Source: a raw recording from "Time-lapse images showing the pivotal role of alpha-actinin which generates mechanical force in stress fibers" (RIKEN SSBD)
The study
The authors use mouse C2C12 myoblasts to study the actin crosslinker alpha-actinin in stress fibers. Cells express either an shRNA against all four alpha-actinin isoforms (a knockdown, not a knockout) or a non-targeting shRNA. The dataset has confocal time-lapse of stress fibers, FRAP of GFP-actin, and phase-contrast migration movies on glass or 2.3 kPa polyacrylamide gel.

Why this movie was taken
It is one of several recordings of a single-cell migration assay, made to compare knockdown and control cells on the two substrates. This one shows knockdown cells, seeded sparsely on fibronectin-coated glass and grown overnight. Grey is phase contrast (Nikon BioStation IM, 37 °C, 5% CO2); there is no fluorescence, so neither alpha-actinin nor stress fibers are labelled. One panel, 25 frames, 10 min apart, 0 to 240 min; 0.441 µm per pixel, field 353 x 265 µm. No stimulus or drug is recorded. Of 7 focal planes 2 µm apart, one fixed plane is shown throughout, so material at other heights may be blurred. Contrast is fixed, bright halos can clip, and drift and background are uncorrected. Whole-field brightness changes are probably instrumental; stationary blurred rings or shading are probably out-of-focus material or optics.

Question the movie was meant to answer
How do alpha-actinin knockdown myoblasts on glass behave over 4 hours, in shape and position, for comparison with control cells?

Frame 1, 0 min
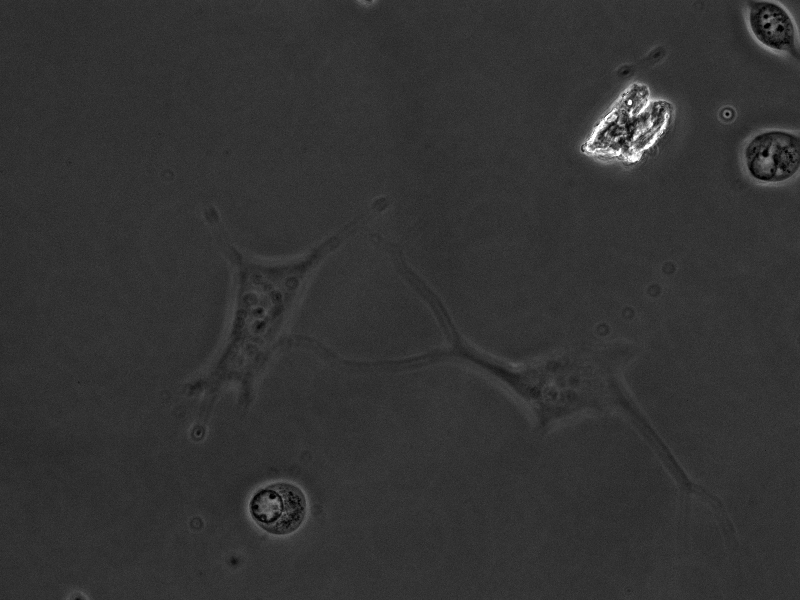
These are C2C12 myoblasts, migratory muscle precursors that grip fibronectin through integrin adhesions. In such cells, actin polymerisation pushes protrusions forward, while myosin II pulls on stress fibers anchored at adhesions to move the body and free the rear. Alpha-actinin crosslinks the actin filaments in those fibers and helps link actin to adhesions. With all four isoforms reduced, the test is whether cells on stiff glass can still hold a shape, coordinate protrusion with retraction, and travel.

After a night on the substrate, two myoblasts are well spread, so residual alpha-actinin or other crosslinkers still allow adhesion and extension. One has a compact body drawn into corner processes; the inward-curved edges between them suggest a cortex under tension, held at a few adhesive points. Its neighbour is stretched into two long, forked arms, one branch reaching the first cell's flank, though contact cannot be confirmed. Such arms could be advancing protrusions or tails that failed to detach; a single frame cannot say, nor tie them to the knockdown without controls.

Three other cells are barely spread. An isolated one is round and still bright-edged; its large pale compartment, studded with dark bodies at the margin, is probably the nucleus with its nucleoli. At the field edge, one cell keeps tapered ends, so it is still attached, while the other holds pale, vacuole-like compartments that suggest ill health. They look sharper than the flat pair, so the focal plane probably lies above the glass.

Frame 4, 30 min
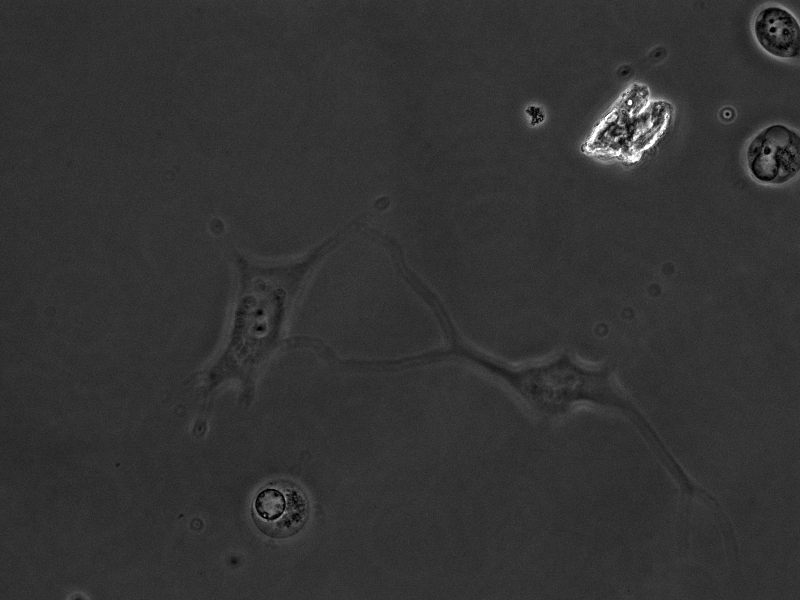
The right-hand myoblast is pulling in its body while its long arms stay anchored. Its broad, thin margins withdraw between 10 and 30 min, leaving a narrower body with scalloped, inward-curved edges and brighter halos, as expected if it also thickens. Myosin II contraction against a few persisting adhesions is the likely cause, so these knockdown cells probably still generate tension, although loss of adhesion along the margins would look similar. The branch points barely move, so this is local retraction, not travel.

The upper branch of its forked arm gains ground at the tip, coming up to the neighbour's upper process by 20 to 30 min. That favours an active protrusion there over a tail left behind, although cytoplasm refilling an existing thin strand would look similar; whether the membranes touch is unresolved. The neighbour holds its position, but its upper-left process fades and its tip shifts slightly inward, suggesting weak retraction.

The isolated round cell loses its bright halo by 20 to 30 min as its outline widens slightly and a clear rim opens around its granules. This suggests water entry diluting the cytoplasm, and probably failing health. At the field edge, one poorly spread cell loses its tapered ends and rounds up, consistent with detachment.

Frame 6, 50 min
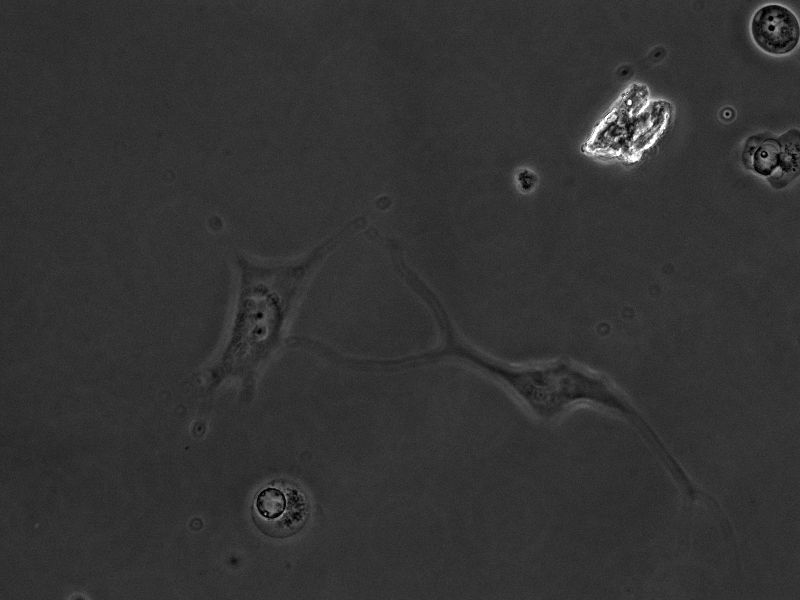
The right-hand myoblast goes on drawing in its body. Its upper shoulder lets go by 40 min, and the scalloped edge straightens into a darker, narrower spindle tapering into the tail. This fits an adhesive corner releasing under tension, with the cell probably thickening as it narrows. The body stays nearly in place, so the cell is changing shape more than travelling.

The earlier gain of its upper branch does not last: by 50 min the tip is thinner and beaded, and a small gap separates it from the neighbour's process, which now ends in a rounded tip. Any contact was therefore weak, or one or both processes pulled back. The tail fork keeps both its branches, so the rear is still held at more than one point. The neighbour's body holds still as its lower process also fades.

At the field edge, the vacuolated cell bulges into smooth lobes by 40 min, suggesting blebbing and failing health; the cell above it becomes rounder.

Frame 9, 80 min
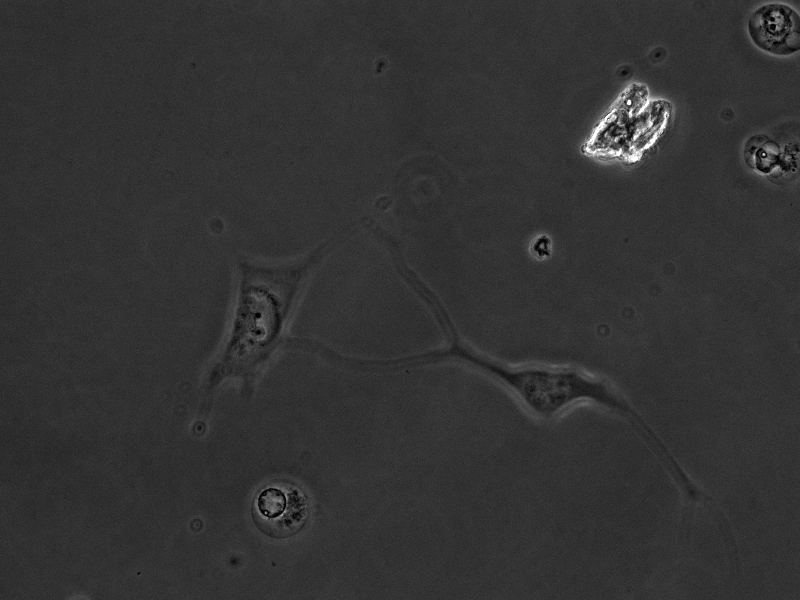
The right-hand myoblast's branch tip has met the neighbour's process again, and the link may be under tension. From 70 min a thin, beaded strand spans the gap, ending at the small rounded tip the neighbour's process formed earlier. By 80 min the upper branch, bowed before, runs nearly straight, and its fork has shifted 2 to 3 µm toward the body. This fits contraction taking up slack against an anchored tip, though whether the hold is on the neighbour or the fibronectin is unresolved. The neighbour's process thins behind its rounded tip, consistent with stretching or with cytoplasm draining back.

The right-hand body stays in place while its upper margin flattens into a smoother, tighter edge, so the large retraction has slowed. The rear fork also holds. With both ends anchored, pulling probably produces tension rather than travel; the knockdown's role needs controls.

At the field edge, the upper rounded cell bulges outward from 70 min and its halo weakens, while the vacuolated cell's lobes enlarge and rearrange, consistent with continuing blebbing in failing cells.

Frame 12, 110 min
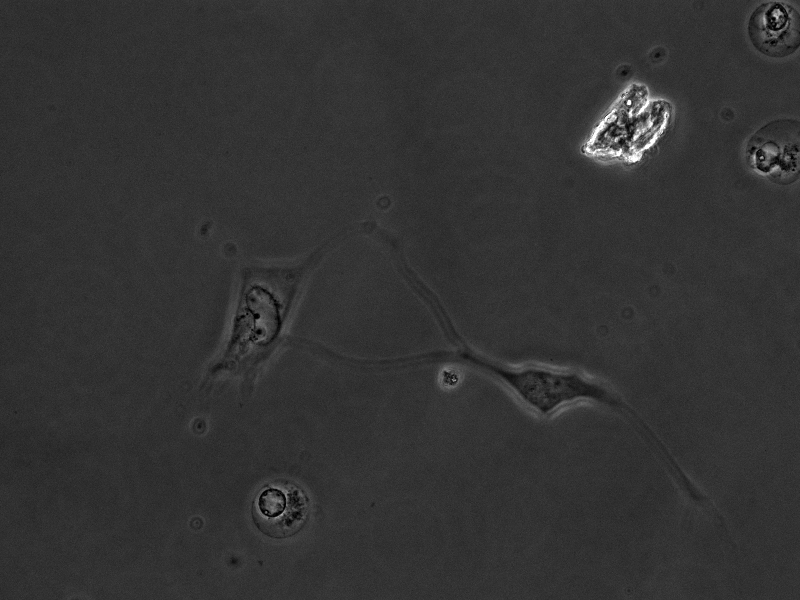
The right-hand myoblast is shortening its front arm against anchored tips. After 90 min its front fork slides about 4 µm toward the body while the body hardly moves, so the shared stem shortens as the branches lengthen. Actomyosin contraction in the stem is a likely cause, though elastic recoil could contribute. The link with the neighbour persists, but its outer part is curved, so the earlier suggestion of a taut connection is weaker; it may be held by fibronectin contacts along its length.

At the rear, the inner branch shortens to a faint stub and the fork shifts slightly toward the remaining one, consistent with one adhesion releasing. The cell is still remodelling its anchors without travelling. The neighbour's lower edge thins into several fine strands, resembling retraction fibers left as the margin withdraws, while its body stays put.

Both field-edge cells now balloon. The vacuolated cell's lobes give way to one smooth, swollen outline. The cell above it loses its halo by 90 min and widens, while its nucleus shrinks by 100 min to a compact, dark-rimmed body set off from pale cytoplasm. Swelling of the cell with shrinkage of the nucleus points to necrotic-type death rather than to division.

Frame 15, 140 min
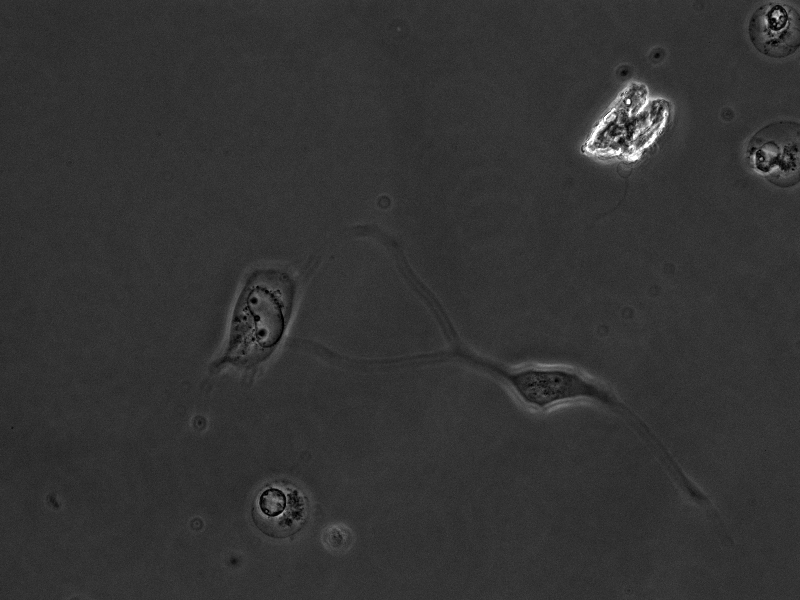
The neighbouring myoblast is letting go at its upper end and contracting around its nucleus. Its wide, angular top still holds at 120 min, then narrows, and by 140 min both upper corners have rounded off. The process toward the other cell is reduced to a few fine strands, resembling retraction fibers. Its brighter edge and more distinct nucleus fit a thickening cell, probably pulled in by cortical myosin II as adhesions fail. The nucleus barely shifts and the lower strands remain, so this is still retraction rather than travel.

This leaves a gap between the two cells by 140 min, yet the right-hand cell's upper branch does not recoil. It keeps its bend, and its tip reaches about 5 µm farther along the track the neighbour has vacated, either by growing or by taking over a remnant of the neighbour's process. Its main hold is therefore probably fibronectin, not the neighbour. Its front fork slides back outward by roughly 5 µm after 120 min, undoing the earlier shortening of the stem. Pull from the anchored branches, or relaxation of the stem, could explain this. The body and rear tail stay nearly fixed.

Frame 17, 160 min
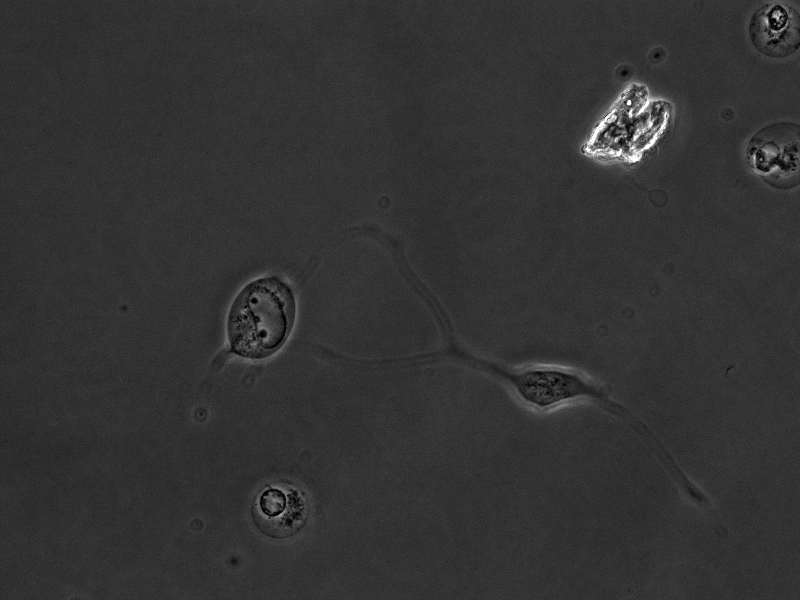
The neighbouring myoblast completes its retraction and becomes a smooth oval. Its tapered lower end draws in from 150 min, and by 160 min a brighter halo rings nearly the whole cell, as expected if it thickens. Cortical myosin II and internal pressure probably round it as adhesions release. One lower-left process and faint strands remain, while other lower fibers give way to a small ring-like remnant, so detachment is incomplete. Mitotic entry is now a real alternative to failing adhesion, because dividing cells also round up and leave retraction fibers. However, its nuclear outline and dark, nucleolus-like bodies persist, so it has not visibly entered mitosis.

The right-hand myoblast's front fork slides another 2 µm or so outward while its body stays put. Its stem and the near part of its tail lose their smooth outline and become patchy, as if cytoplasm is draining from them into the body. Its rear tail becomes more bowed, and the fine thread beyond it shrinks to a faint bead that moves about 5 µm inward, so the outermost part of this anchor is probably being withdrawn. The cell is still adjusting its arms rather than travelling.

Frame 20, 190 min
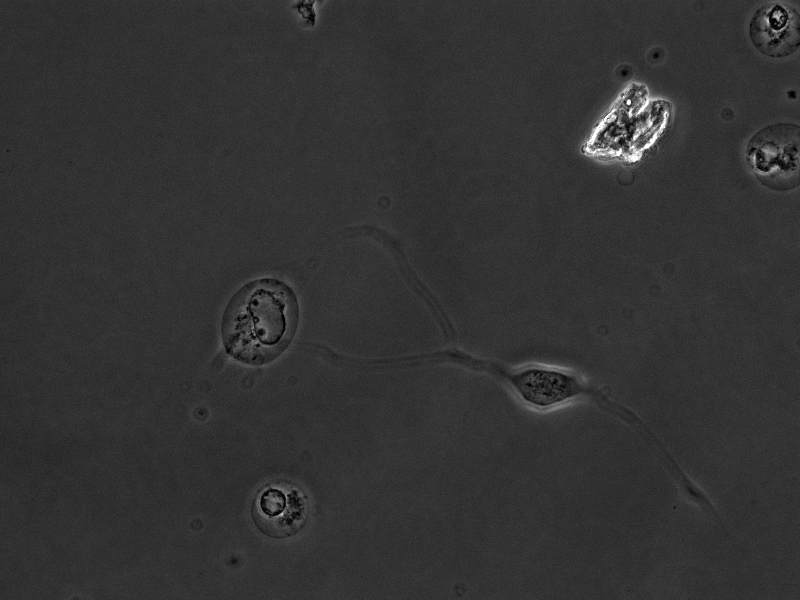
The neighbouring myoblast is now swelling rather than contracting. Its oval widens at each step, and its outlined area grows by about 20% between 160 and 190 min. The bright halo fades, and a clear rim appears around the granular cytoplasm. This fits water entry diluting the cytoplasm while a weakened cortex no longer holds the cell in, much as the field-edge cells ballooned, though slight flattening could contribute. Its nucleus, in contrast, starts to shrink, from about 26 to 23 µm long, after keeping its size through the rounding. Mitosis is now less likely, because the nuclear outline and nucleolus-like bodies persist and the outline looks more irregular. Its last lower-left process shrinks to a faint stub. Failing health is therefore my best guess, and it cannot be tied to the knockdown here.

The right-hand myoblast stays put but redistributes tension among its arms. Its front junction shifts until the stem runs nearly straight into the lower branch, leaving the upper branch joining from the side, so the lower branch may now carry more load. Beyond the rear tip, the bead is replaced by a faint thread at 180 min that has shortened by 190 min, while the thick rear end holds, so the outermost contact is unstable but the main anchor is not.

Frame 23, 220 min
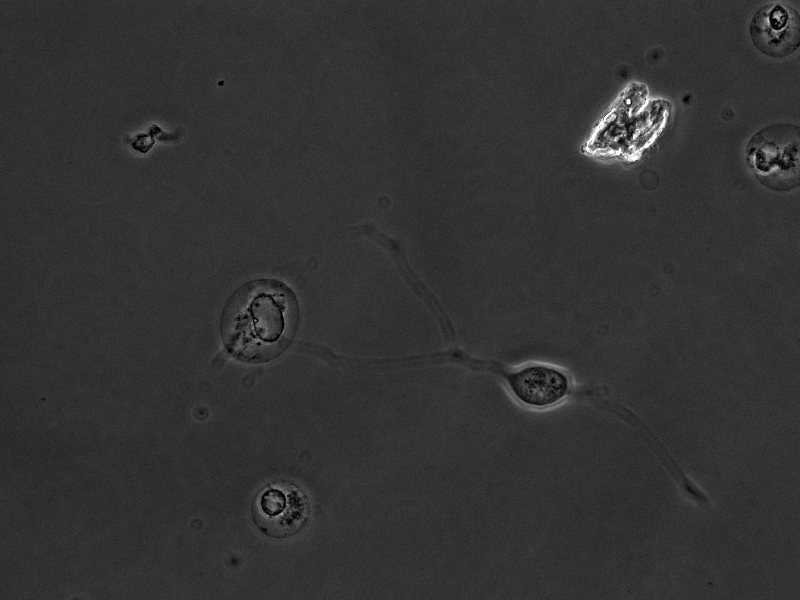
The right-hand myoblast is now rounding up its body while its arms stay out. Its tapered rear shoulder draws in steadily from 200 min, so by 220 min the spindle has become a plump oval that meets the tail at a narrow neck. The rear edge moves forward by about 6 µm but the front of the body barely shifts, so this is mainly contraction, not travel. Cortical myosin II probably gathers cytoplasm around the nucleus as adhesions beneath the body release, much as the neighbour did before it swelled; early failing health or preparation for division remain possible. The upper branch thins at its tip. The thread beyond the tail disappears while the thick rear end stays in place, so the main rear anchor probably lies at that thickening.

The neighbour's swelling has nearly levelled off, suggesting its water entry is slowing. Its outline becomes smoother and its nucleolus-like bodies less distinct, while its nucleus continues to shrink within an intact outline. A shrinking nucleus with fading nucleoli inside a swollen cell fits dying better than mitosis.

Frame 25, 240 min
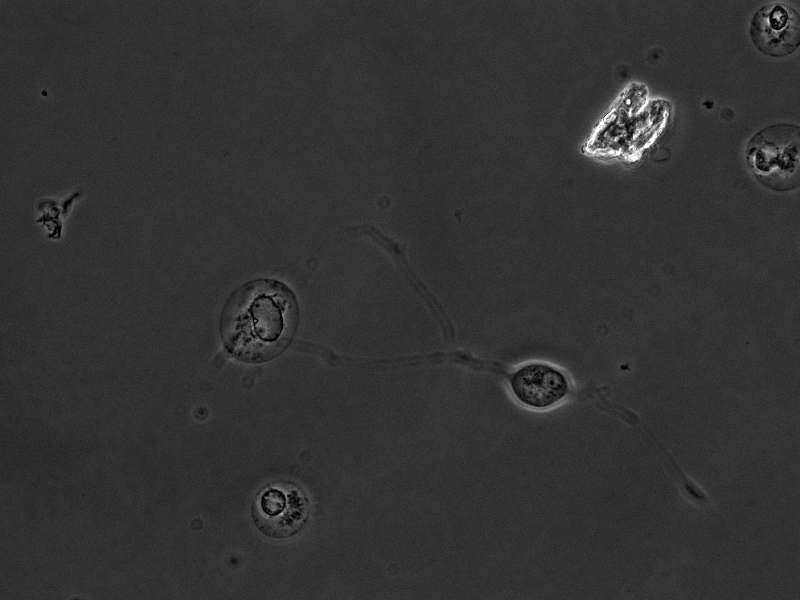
The right-hand myoblast nearly completes the rounding of its body. The pointed front end that funnelled into the stem draws in, so by 240 min a rounder, bright-edged body meets its arms at narrow necks. Cortical tension is probably still gathering cytoplasm as adhesions under the body release. The arms stay extended but become thinner and patchier, especially the lower branch and the near part of the tail, as if draining or partly lifting out of focus. Its granules still rearrange from frame to frame, so it is probably alive. A pale, round area inside may be the nucleus or a vacuole, so division and failing health both remain open.

The neighbour has stopped swelling, and its granules barely rearrange around a sharp nuclear outline that has shrunk to about 19 µm long. With little visible organelle movement, it is probably dying or dead. It now resembles the isolated round cell, which also has a small, dark-rimmed nucleus in pale, nearly still cytoplasm.

Over four hours, both spread knockdown cells retracted and rounded with little net travel; only controls can show whether the knockdown is responsible.

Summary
C2C12 myoblasts hold their shape by balancing actomyosin tension against integrin grip on fibronectin; to travel, they must couple front protrusion to rear release. At 0 min, two knockdown cells are spread between adhesive processes. The right-hand cell withdraws its thin margins by 30 min and narrows to a spindle by 50 min. Its front fork then slides about 5 µm back and forth while its body largely stays put, so remodelling does not become travel. The neighbour lets go at its upper end by 140 min and becomes a smooth oval by 160 min. It then swells by about a quarter in area, mostly by 190 min, loses its halo, and falls nearly still as its nucleus shrinks. This probably reflects adhesion loss under cortical tension, followed by failing volume control and death. The right-hand cell rounds from 200 to 240 min, leaving thin, patchy arms, but its granules still move. All three poorly spread cells become pale, and at least two balloon, so poor health probably dominates much of this field. None visibly divides.

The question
This movie answers partly. It shows clearly that both initially spread cells lose their spread shape and make little headway: each nuclear region shifts by less than about 10 µm. The 0, 50 and 140 min frames show margin loss and narrowing with little displacement; 190 and 240 min show swelling in one cell and rounding in the other. One branch gains a few micrometres by 30 min and again by 140 min, but the body does not follow.

The collapse is not typical of the knockdown. In three other knockdown fields on glass most cells keep their long arms for four hours and four measured nuclei move about 10 to 40 µm; only one cell rounds and then loses its halo. Of two control fields, one holds a broadly spread cell whose nucleus moves about 10 µm, and in the other a cell divides and both daughters respread. In other work, depleting all alpha-actinin isoforms lowers traction on the substrate without reducing myosin activity, and weaker crosslinking is proposed to speed adhesion turnover and migration [PMC11347286]. Tension-driven retraction is compatible with that, but near-immobility is not what it predicts. With two spread cells, one probably dying, and no stress-fiber or viability label, this field is weak evidence about migration.

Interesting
1. Several cells seem to follow one sequence: rounding, halo loss, swelling, then stillness. In oncosis, a necrotic-type death, cells also swell and push out fluid-filled blebs with few organelles [PMC11393741]. The cause could be culture stress, light or knockdown; its rarity in the other knockdown fields makes knockdown alone less likely. I am fairly confident of the sequence, not of its cause. Propidium iodide and annexin V, with control cells and reduced illumination, would test it.

2. Nuclei shrink while their cells swell. The neighbour's nucleus keeps its length, about 26 µm, through rounding, then falls to about 19 µm by 240 min. The isolated cell's nucleus narrows from about 13 to 10 µm although that cell was round from the start. Release from flattening therefore explains this poorly, and chromatin condensation or water loss from the nucleus is more likely. Oncotic nuclei are described as swelling first and condensing late [PMC11393741], so the early shrinkage is unexpected. Hoechst-stained three-dimensional stacks, measuring nuclear volume, would test it.

3. The right-hand cell's arms outlast its spread body, becoming patchy from about 150 min and retaining a thick, dark swelling at the rear fork. Adhesions there may persist while cytoplasm drains and membrane tension beads the tubes. Persistence is clear except where arms fade from focus; mechanism is a guess. Other focal planes, paxillin and actin reporters, and laser cutting would test it.

